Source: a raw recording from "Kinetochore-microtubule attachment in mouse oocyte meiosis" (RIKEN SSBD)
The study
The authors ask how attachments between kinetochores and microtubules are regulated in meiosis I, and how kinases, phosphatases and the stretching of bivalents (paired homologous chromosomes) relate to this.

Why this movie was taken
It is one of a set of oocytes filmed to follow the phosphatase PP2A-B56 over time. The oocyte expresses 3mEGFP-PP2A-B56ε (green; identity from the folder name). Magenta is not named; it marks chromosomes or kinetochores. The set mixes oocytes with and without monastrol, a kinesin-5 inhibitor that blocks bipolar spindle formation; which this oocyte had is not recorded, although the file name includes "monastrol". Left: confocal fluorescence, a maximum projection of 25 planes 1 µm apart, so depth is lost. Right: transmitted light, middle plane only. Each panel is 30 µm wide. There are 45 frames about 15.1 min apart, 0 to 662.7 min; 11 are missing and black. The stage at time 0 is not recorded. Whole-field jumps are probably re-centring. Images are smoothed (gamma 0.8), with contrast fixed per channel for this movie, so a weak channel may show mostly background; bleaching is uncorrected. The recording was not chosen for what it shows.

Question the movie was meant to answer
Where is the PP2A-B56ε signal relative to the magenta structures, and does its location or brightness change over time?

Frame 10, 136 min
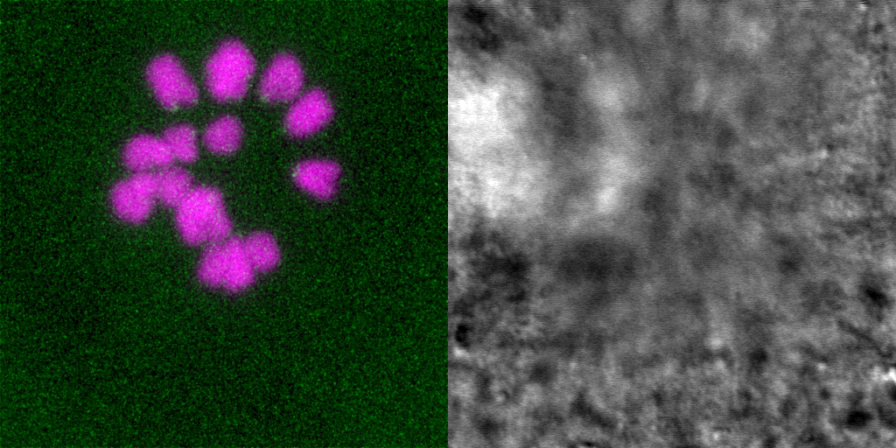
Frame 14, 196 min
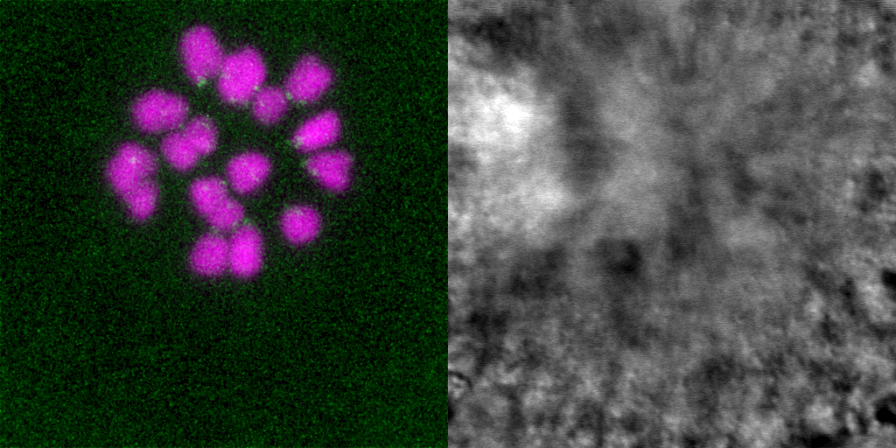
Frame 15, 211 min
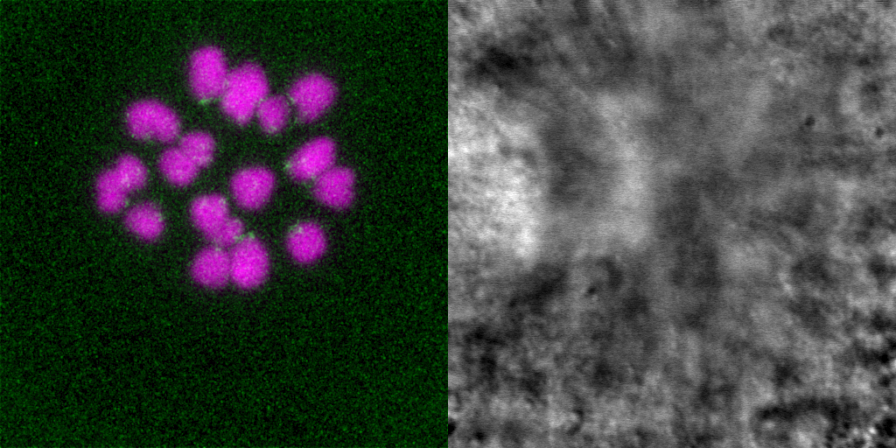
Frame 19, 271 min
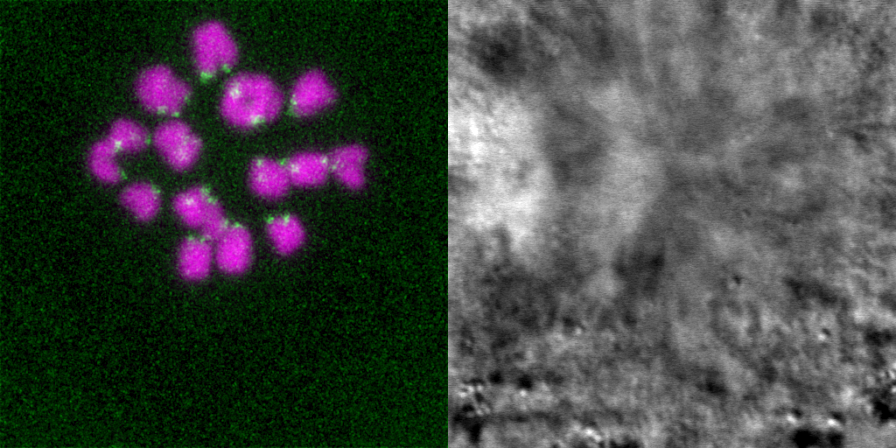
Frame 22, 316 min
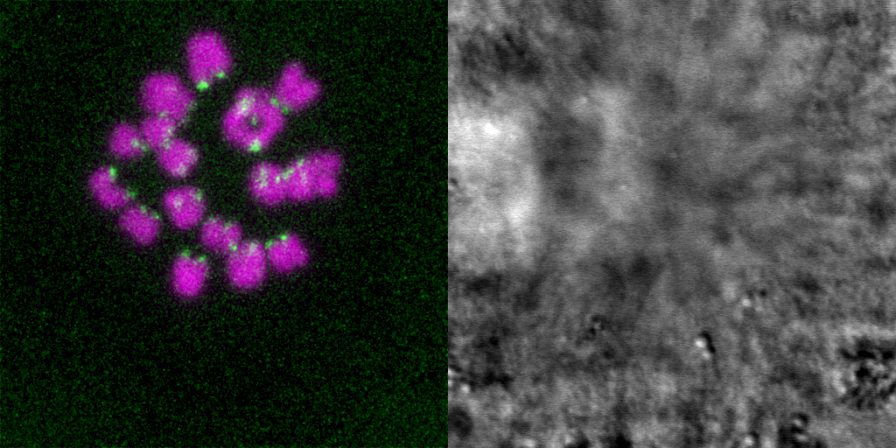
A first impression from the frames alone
PP2A-B56ε keeps accumulating at probable kinetochores for hours without bipolar stretching. Seen: weak spots at 120 min become bright spots on nearly all bivalents by 422 min. The cytoplasmic signal falls meanwhile, and there is no plate and no general stretching. Inference: PP2A-B56ε recruitment seems driven by time, BubR1 binding or attachment state rather than inter-kinetochore tension. The rise is gradual, not a switch tied to one visible rearrangement, so a slow clock such as CDK1 activity or kinetochore maturation is an attractive candidate. Tension-independent accumulation in oocytes has been reported in other work (PMC7072534), so the slow kinetics are the less expected part.

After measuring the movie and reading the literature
Phosphatase slowly builds up on unstretched egg chromosomes
In one maturing mouse egg whose paired chromosomes stay in a largely unstretched ring, a phosphatase gathers over about five hours at probable chromosome attachment sites, in line with what the paper that made this recording already concluded.

Before a mouse egg divides, each chromosome pair must be pulled to opposite sides. In many cells the stretch this causes is thought to tell the attachment machinery that it is correct. Does PP2A-B56, a phosphatase that stabilises attachments, need that stretch to arrive?

What could not be tested comes first. No microtubules, named kinetochore marker, Cdk1 activity or BubR1 state were imaged, and drug treatment is not recorded. The cause is therefore untested here, and 'kinetochore' and 'monopolar' are inferences.

The observation itself holds in this one oocyte. After envelope breakdown (45-60 min), spots exceed a cytoplasm null in 6 of 9 chromatin objects at 120 min and 21 of 21 at 422 min. Contrast rises smoothly with a midpoint of 267 min and a 10-90% time of about 198 min. Of 15 objects at 196 min, 10 were linked to 422 min and all 10 brightened; 5 were lost. Raw spot brightness rises from 0.20 to 0.72 while cytoplasm dims, so bleaching and background subtraction do not explain it. At 422 min 26 of 29 measured spots face the rosette centre. The signal plateaus, then declines after about 560 min.

Most bivalents stay compact: at most one object per frame exceeds an aspect ratio of 1.8. But 3 of 10 linked objects lengthened, and a maximum projection cannot show stretch along depth. 'Without general stretching' is the widest wording the pixels allow.

The other movies limit the claim. The slow rise appears in L7 as well (2 of 4 oocytes), but L7's bivalents are already rod-like at 151-181 min, before its spots peak at 271 min. It cannot show independence from tension, and I withdraw my earlier statement that its peak came before stretching. L4 falls from 0.27 to 0.10 at nearly constant cytoplasm, the opposite trend. L3 is too weak to read. Thus 1 of 4 oocytes shows the full pattern.

The conclusion is published. The record's abstract says PP2A-B56 is progressively recruited to kinetochores, depending on BubR1 phosphorylation resulting from the timer Cdk1, and independent of bivalent stretching. The review cited by the first reader describes that same study, so it is not independent support, and it cautions that Cdk1 or Plk1 had not been shown to set the timer in oocytes. I could not find the full paper.

One lead remains: in both dividing oocytes the signal drops before anaphase. Crowding, spindle movement and projection could produce that, so its probability is low.

Overall: a real rise in one oocyte, consistent with a result already in the source. Interest is low.

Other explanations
1. Bleaching, background subtraction or display contrast: for: cytoplasm dims and clips late. Against: raw spot brightness more than triples, and bleaching would lower it. Under 3%.
2. Focus, depth or crowding in the projection: for: maximum projection; objects separate early on, which helps detection. Against: 10 of 10 linked objects brighten at frames 14-29, when the rosette is already spread, and chromatin area changes little (101 to 116). About 5%.
3. Bipolar stretching along the optical axis: for: depth is lost, 3 of 10 linked objects elongate in the plane. Against: rosette for hours, spots facing centre, no anaphase. About 10%.
4. More fusion protein being made from injected mRNA: for: reporters can accumulate. Against: cytoplasm falls, though bleaching could hide synthesis. About 7%.
5. Attachment state or kinetochore enlargement rather than a timer: no marker here, so not separable from a clock. About 30% as a contributor; compatible with the best explanation, which makes no claim about cause.

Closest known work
Nearest opened: PMC7072534 (review; passages read): says Yoshida et al. found phosphorylated BubR1 and PP2A-B56 accumulate at kinetochores in meiosis I independently of tension, and suggested rising Cdk1/Plk1 as the timer. Same system and conclusion. It cites the source paper, so it is not independent support. What is left as new: only the per-oocyte timing, and the unproven falls in L4 and L7.
Source paper (abstract only, through the record): same reporter, oocyte and conclusion.
PMC7363986 (passages read): cites the same paper for stabilisation through CDK1-BubR1-PP2A at 4-6 h after breakdown; differs in studying vitrified oocytes.
PMC6398977 (not opened; abstract): kinetochore B56 isoforms bind preferentially to BubR1; no oocyte time course in the abstract.
PMC7787666 (not opened; abstract): BUB-1 recruits B56 in C. elegans oocytes.

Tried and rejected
Withdrawn: L7 as evidence for stretching independence; its bivalents are rod-like from frame 11. Background-subtracted brightness alone was rejected because cytoplasm clips to zero late, so raw values and a null-corrected contrast were used. Peak counting with a cytoplasm-noise threshold was unreliable after frame 32 (outside peaks rise to 46). The first tracking attempt crashed; the rerun linked 10 of 15 objects, without manual checking. The earlier line-against-logistic comparison used different frame ranges and was redone on the same frames. The per-object null is noisy in frames with stray bright pixels (0.207 at main frame 29; up to 0.352 in L4), and L4's per-object fall is shallower (0.45 to 0.25) than its top-30 fall. L3 gave no usable curve. Individual kinetochores were not tracked, and no 3D data were available.

